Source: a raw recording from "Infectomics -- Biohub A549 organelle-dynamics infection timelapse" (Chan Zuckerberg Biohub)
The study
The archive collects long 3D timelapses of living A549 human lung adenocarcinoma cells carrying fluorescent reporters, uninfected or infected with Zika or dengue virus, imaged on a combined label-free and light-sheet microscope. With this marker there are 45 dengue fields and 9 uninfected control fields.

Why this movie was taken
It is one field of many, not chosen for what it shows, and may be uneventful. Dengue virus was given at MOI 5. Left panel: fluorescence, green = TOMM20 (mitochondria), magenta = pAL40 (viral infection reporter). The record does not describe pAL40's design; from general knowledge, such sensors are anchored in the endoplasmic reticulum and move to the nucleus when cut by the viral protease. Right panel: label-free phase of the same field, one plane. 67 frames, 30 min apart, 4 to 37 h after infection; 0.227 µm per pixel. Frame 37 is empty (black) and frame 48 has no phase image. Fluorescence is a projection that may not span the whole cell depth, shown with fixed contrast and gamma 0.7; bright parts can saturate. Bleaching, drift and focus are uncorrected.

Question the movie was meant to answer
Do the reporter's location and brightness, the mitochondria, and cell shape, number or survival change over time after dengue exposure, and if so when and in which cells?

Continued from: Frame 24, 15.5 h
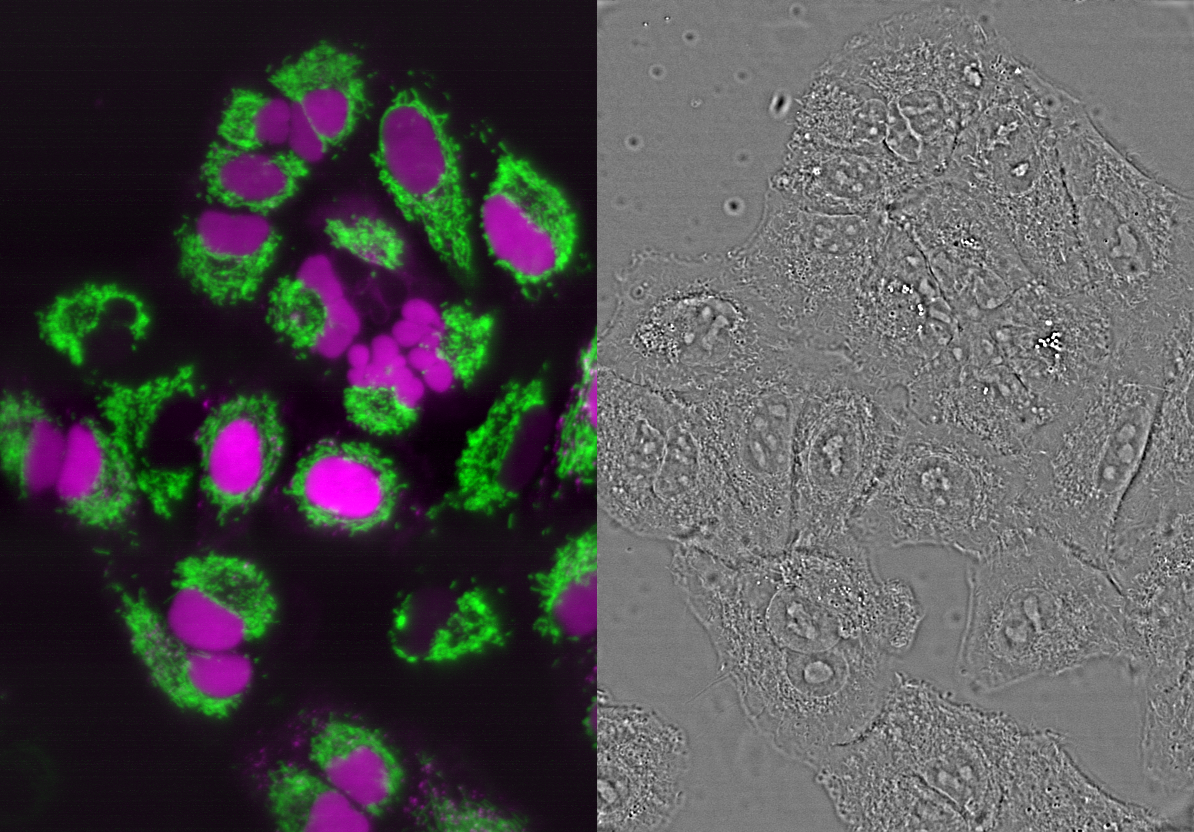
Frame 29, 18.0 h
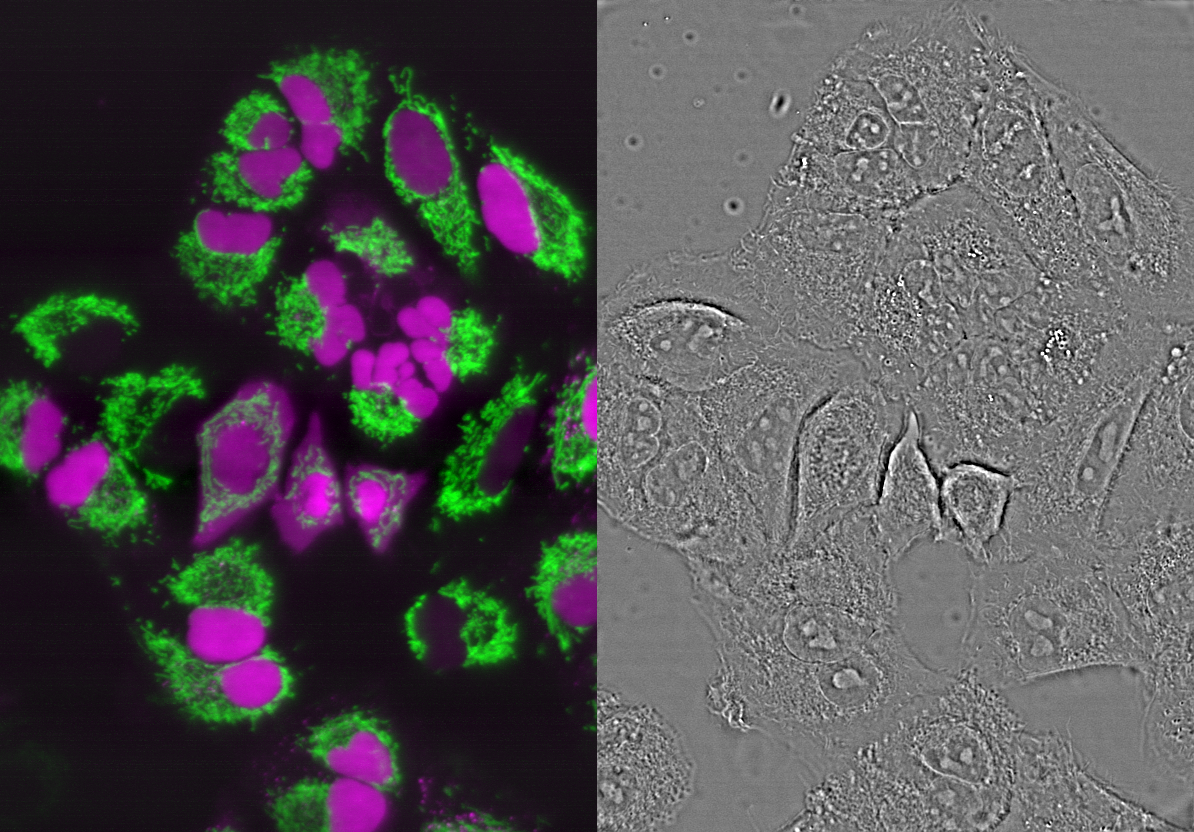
The two strongest reporter responders are still cycling, so apparent dengue protease activity has not blocked mitosis. The compact cell rounds by 17.5 h and yields two angular daughters by 18.0 h. As it rounds, pAL40 floods the cytoplasm, probably through nuclear envelope breakdown, then concentrates again in both small, re-forming nuclei while much remains cytoplasmic. Such rapid, diffuse spread and recovery suggests a soluble, importable sensor, as expected after cleavage from the ER.

The spindle-shaped cell keeps its bright nucleus through 17.5 h, then loses nuclear pAL40 to its cytoplasm by 18.0 h while still spread. Early mitosis is likely, but nuclear rupture or early death remains possible. Low nuclear signal in either cell does not mean the infection response has reversed.

Nuclear pAL40 strengthens in the paired cells below and the elongated right-hand cell, while weak expressers stay dim. The elongated cell's upper neighbour does the opposite, its nucleus fading gradually without division; sensor turnover, dilution as the nucleus grows, or bleaching could explain this. Mitochondria remain threadlike throughout the field, including in the two new daughters.

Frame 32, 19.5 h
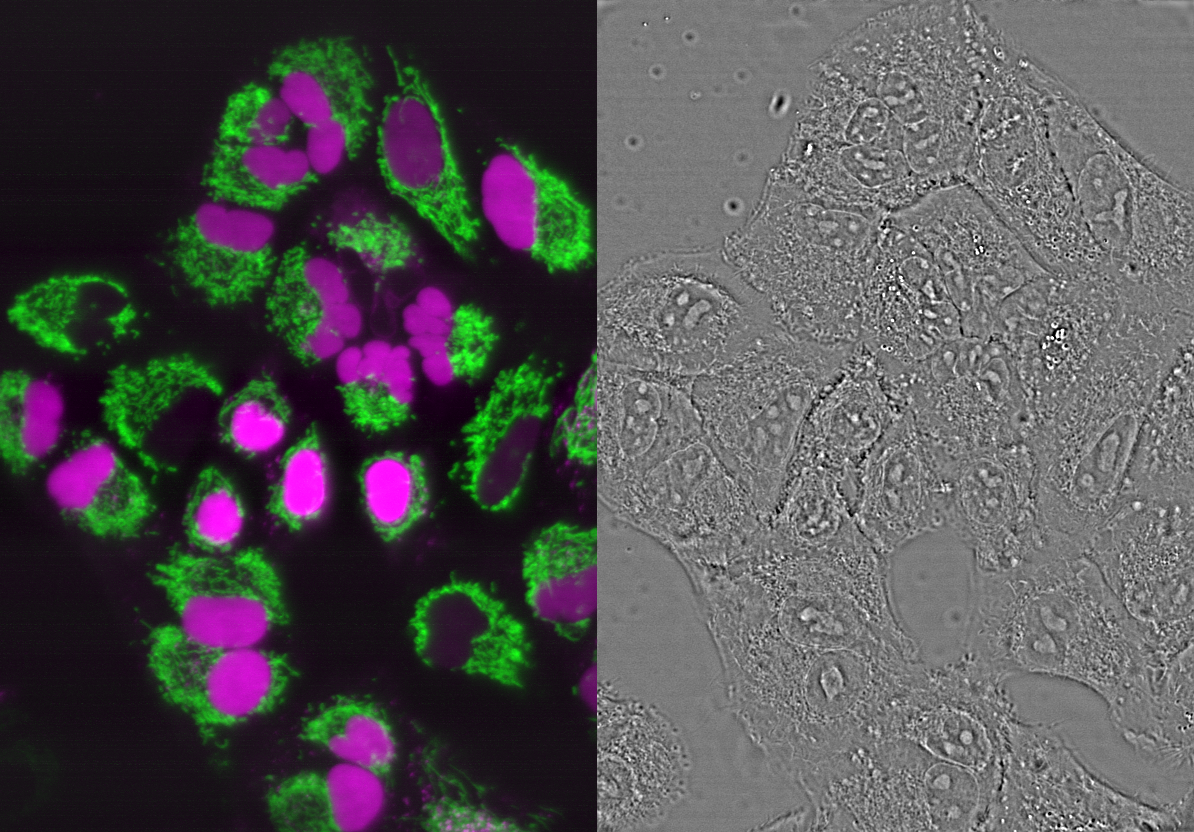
The spindle-shaped cell completes mitosis, ruling out the nuclear rupture or early death I left open at 18 h. It rounds by 18.5 h with pAL40 and mitochondrial threads throughout its interior, and by 19.0 h two small daughters each hold a bright nucleus. The compact cell's daughters are one step ahead: their nuclei have recaptured nearly all the cytoplasmic pAL40 by 18.5 h, and they have flattened in phase.

The rapid refilling, within about 30 min, probably reflects re-import of already cleaved sensor as nuclear envelopes and pores reassemble, rather than a burst of new protease activity. Concentration into smaller nuclei may add to their brightness, and near-saturation hides further gain. Both strong responders have therefore divided without losing their reporter signal.

The daughters' mitochondria surround their nuclei as fine networks. The weak expressers stay dim, one central-cluster nucleus still shows only faint rims, and no cell death is evident.

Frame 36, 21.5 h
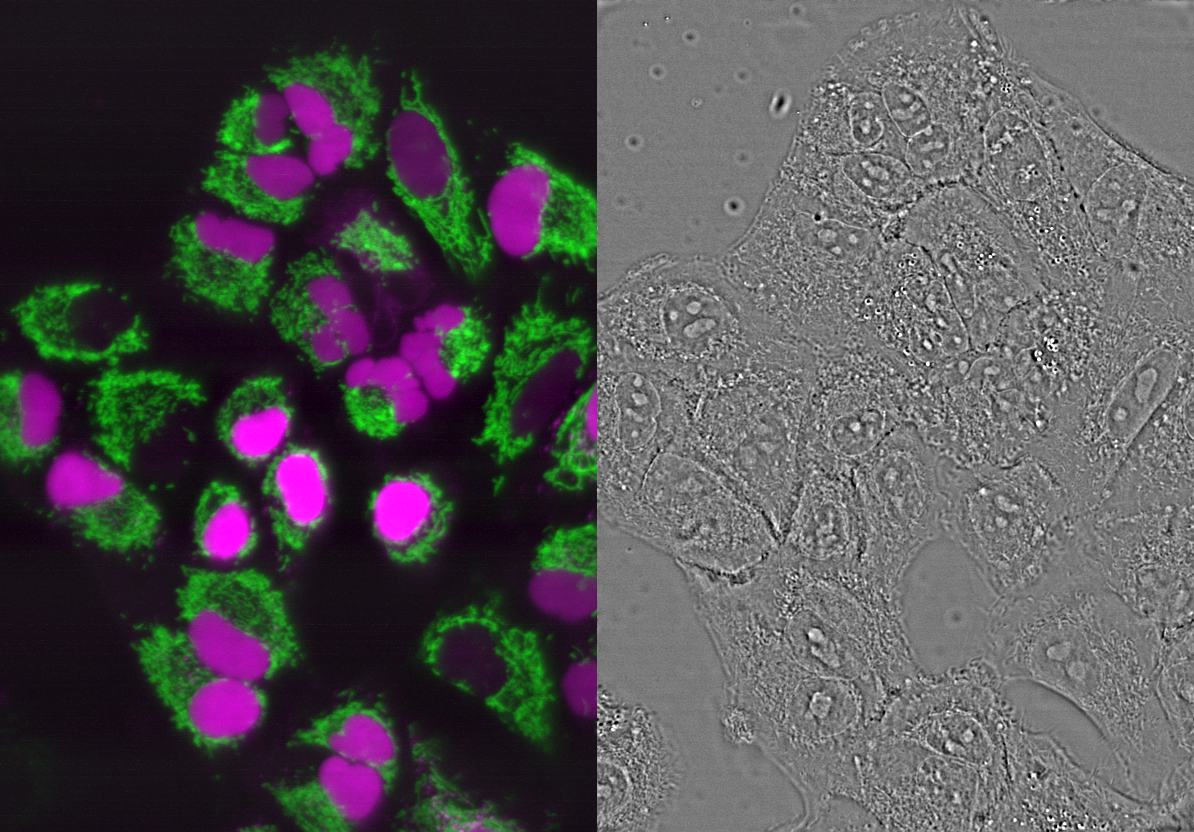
The strong responders' four daughters are settling into early interphase with their converted reporter retained. Their nuclei become smoother and somewhat larger, the notch in the upper left-hand one fills by 20.5 h, and mitochondria spread into open networks around or beside them. This probably reflects nuclear import, chromatin decondensation and growth after mitosis, although near-saturated pAL40 can exaggerate nuclear size and hide further protease activity.

The moderately bright nuclei gain little while their cytoplasm stays largely free of pAL40. Those cells may also have converted most of their sensor, so the remaining brightness differences may reflect expression as much as infection stage; I leaned too heavily on uneven infection earlier. Weak expressers remain dim and uninformative.

The central daughters' lobes pack closer together without losing pAL40, supporting flexible, intact nuclei. The lower-right weak expresser redistributes its mitochondria into a trailing arm as it reshapes. Networks stay threadlike, with no new division or death, so apparent conversion still precedes visible cell damage.

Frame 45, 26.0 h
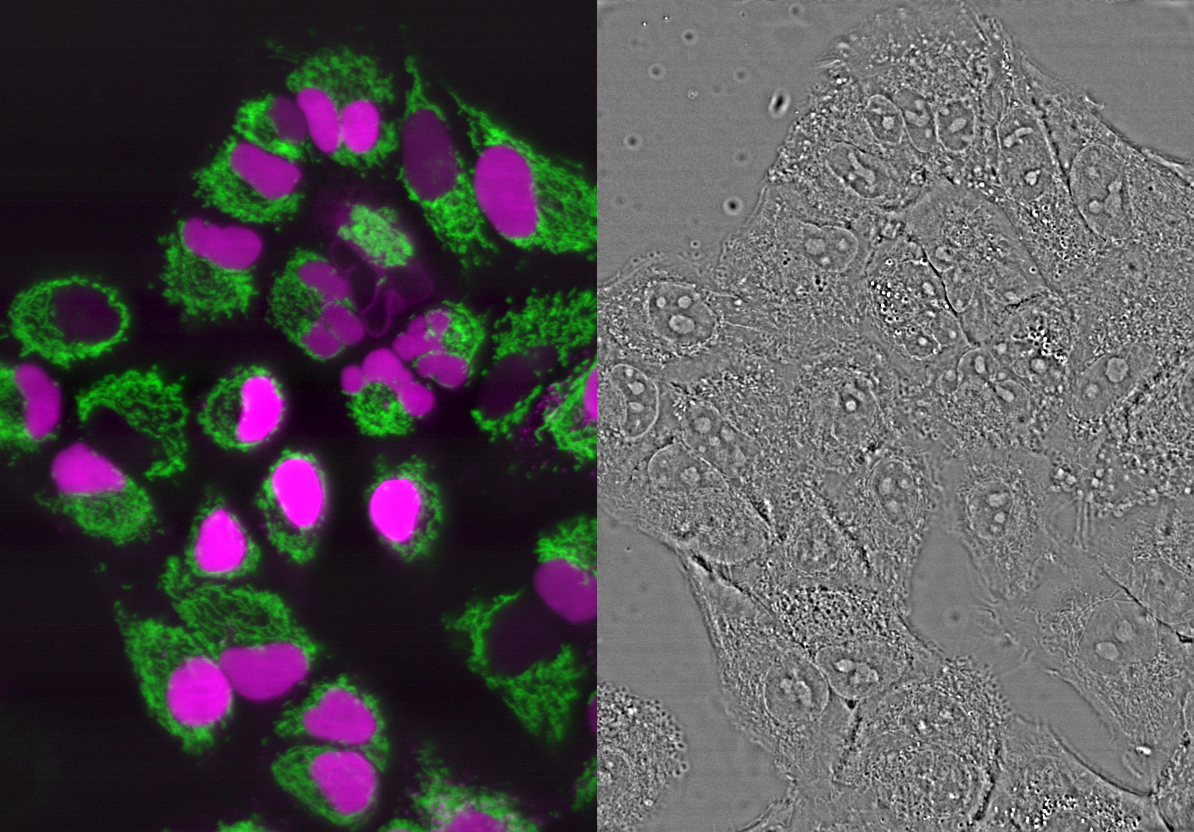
The strongest responders stay alive with their converted pAL40 held in the nucleus, while one of their nuclei remodels. The upper left-hand daughter's nucleus elongates by 24 h, then bends into a kidney shape whose hollow faces its mitochondria-rich cytoplasm. Flavivirus replication membranes are known to converge beside the nucleus [PMC10754076] and might press on it here, but that is a guess; ordinary cytoskeletal pressure is equally possible, since its similarly bright neighbours stay oval or taper.

In the uppermost cell, the two abutting compartments separate into distinct oval nuclei by 24 h within one mitochondrial territory. This favours a binucleate cell over the single lobed nucleus I left open at 12.5 h. Both nuclei also gain pAL40, one by about two fifths from 21.5 to 26 h, so conversion probably continues in this slower cell, though depth could contribute.

The paired cells below spread, and the upper one opens its mitochondria into long threads. Dengue has been reported both to elongate mitochondria and to impair their fusion [PMC12469820, PMC4696832], and spreading alone could expose threads, so this shape is not diagnostic. The right central daughter's lobes look dimmer and rimmed at 26 h; sensor loss or a depth change could explain this. No division or death is evident.

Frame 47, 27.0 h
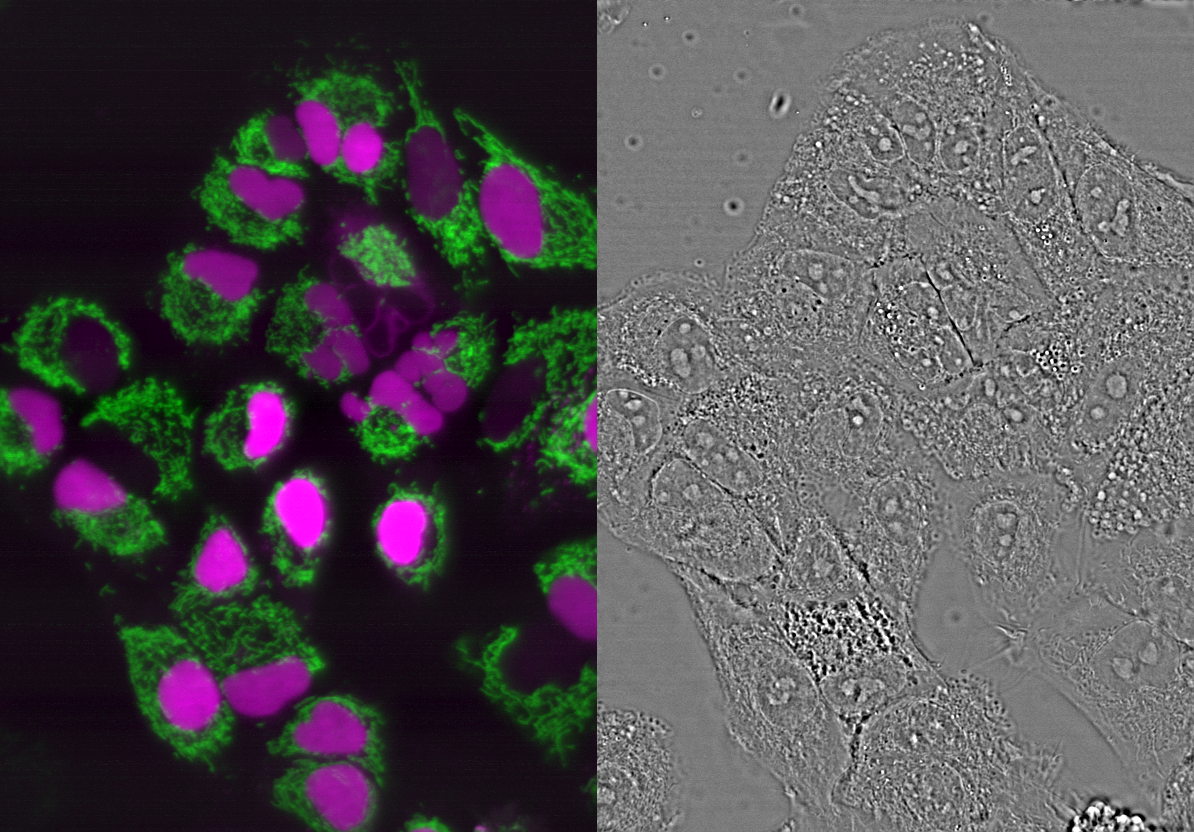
Three cells now show visible cytoplasmic change, but no cell is clearly dead. The upper of the paired cells below fills with refractile granules or vacuoles that intensify from 26.0 to 27.0 h, and its nucleus flattens beneath them. Its TOMM20 network stays threadlike and its nucleus keeps pAL40, so outer mitochondrial membranes and nuclear envelope probably remain intact. At the right edge, a cell with a bright nucleus becomes packed with coarse refractile vesicles by 27.0 h. Lipid droplets, swollen endolysosomes or rearranged ER could make this contrast, as could cell thickening or ordinary stress.

At the lower edge, a spread, already granular pAL40-positive cell abruptly draws up into a lumpy, refractile mass between 26.5 and 27.0 h. Mitosis is possible, but the lumps may be blebs of early death; the frame edge cuts it off.

The right central daughter's lobes look evenly filled again, but they are dimmer than at 26 h, so gradual loss or dilution of sensor is likelier than a passing depth effect. The lower left-hand strong-responder daughter also starts to dim while its three counterparts stay saturated, showing that high nuclear signal need not last. The kidney-shaped nucleus persists, while two upper-left nuclei also develop notches; because those are only moderately bright, indentation does not simply track reporter strength.

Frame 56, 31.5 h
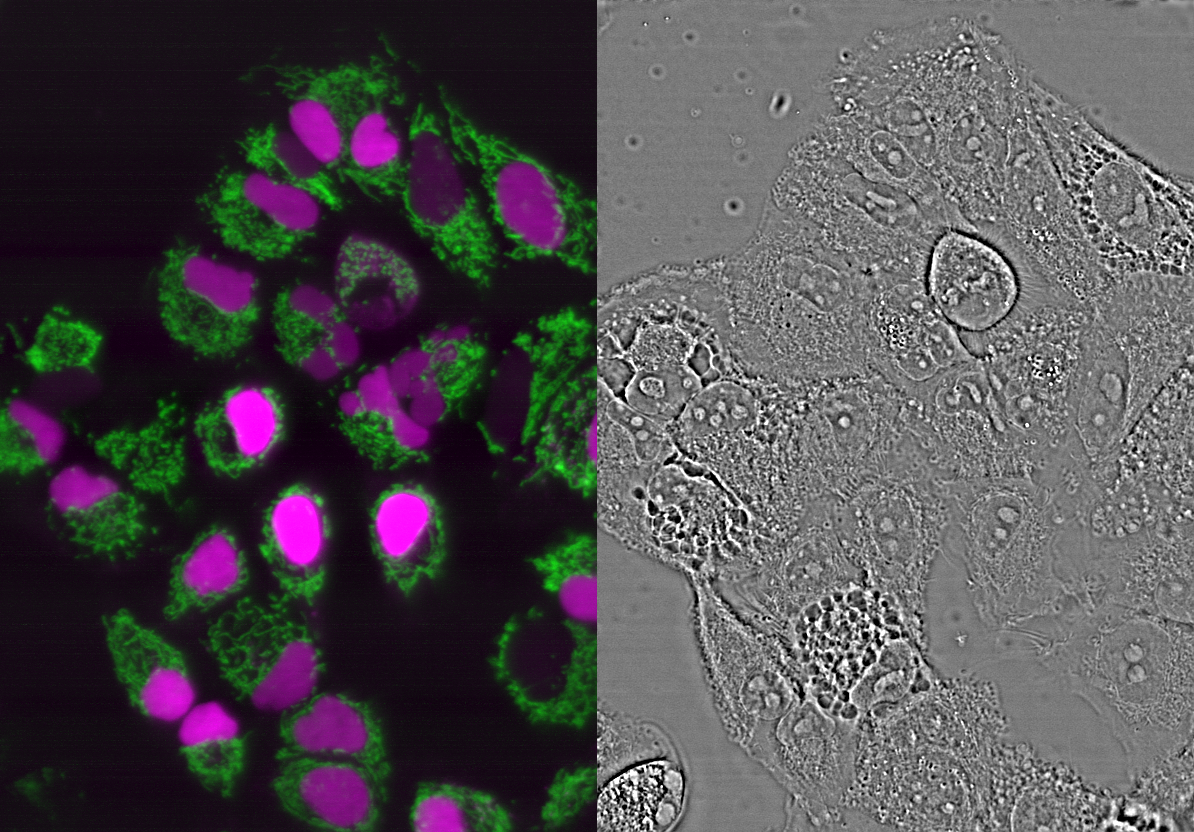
Several cells' cytoplasm is now swelling with vacuoles, the broadest apparent stress so far. In the upper paired cell, the 27 h granules enlarge into a honeycomb. Similar vacuoles fill the weak left-hand and right-hand cells from 28 h, the left-hand one's moderately bright neighbour below by 30 h and the elongated upper-right cell by 30.5 h. TOMM20 threads persist, though the weak left-hand cell's network contracts into a compact patch, and the right-hand weak cell's vacuoles have already subsided by 31.5 h. ER-derived vacuoles, as reported with Zika [PMC6971992], or swollen endolysosomes could explain this. The brightest responders lack vacuoles, so swelling does not simply track reporter signal; one of them, the lower left-hand daughter, keeps dimming without other visible damage.

The cell left of the honeycomb cell divides: pAL40 floods it at 28 h, and two daughters refill their nuclei by 29 h. The cluster's rim-only cell rounds at 31.5 h as its rims give way to diffuse pAL40, favouring envelope breakdown at mitotic entry.

At the lower-left corner, a cell blebs by 28.5–29 h, then stays rounded and refractile, probably dying. The lower-edge cell's lumps persist for hours, making death likelier than mitosis.

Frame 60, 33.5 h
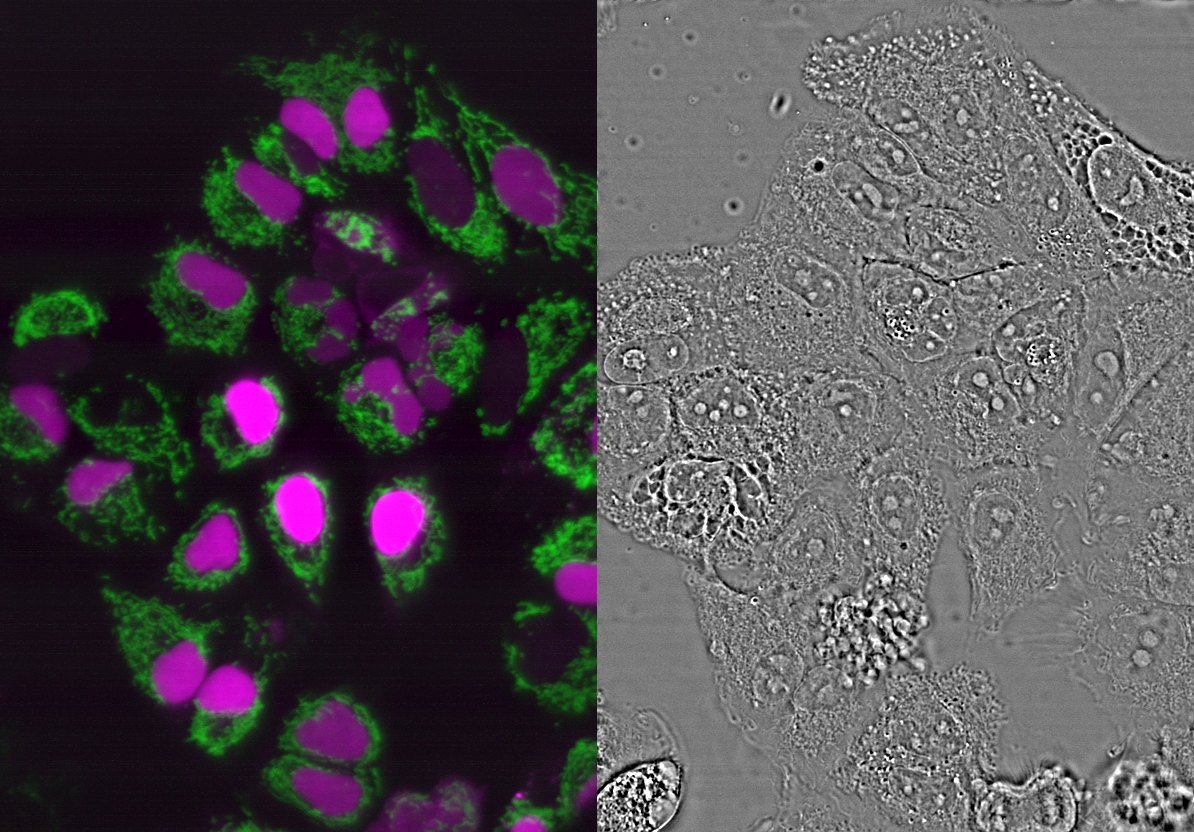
Vacuolated cells now diverge: one dies while another recovers. The honeycomb cell keeps its TOMM20 network and a filled, slowly dimming nucleus through 32.5 h. By 33.0 h it collapses into a blebbing mass with a small nucleus, and by 33.5 h nearly all TOMM20 and pAL40 signal is gone. Blebbing and nuclear shrinkage suggest apoptosis, but hours of vacuolation before a sudden collapse also resemble the paraptosis-like death reported with Zika [PMC6971992], and such complete signal loss suggests membrane rupture; virus-driven ER stress is a plausible cause. In contrast, the weak left-hand cell's vacuoles subside as it flattens, so swelling is not always terminal.

The rim-only cell divides by 32.0 h, confirming mitotic entry. Its flattening daughters keep pAL40 largely in the cytoplasm, unlike the strong responders' rapidly refilled nuclei, as expected if their sensor is still mostly ER-bound.

At the lower edge, pAL40 floods another cell by 33.0 h, and it blebs by 33.5 h: death or mitosis. The brightest responders remain unvacuolated with threadlike mitochondria.

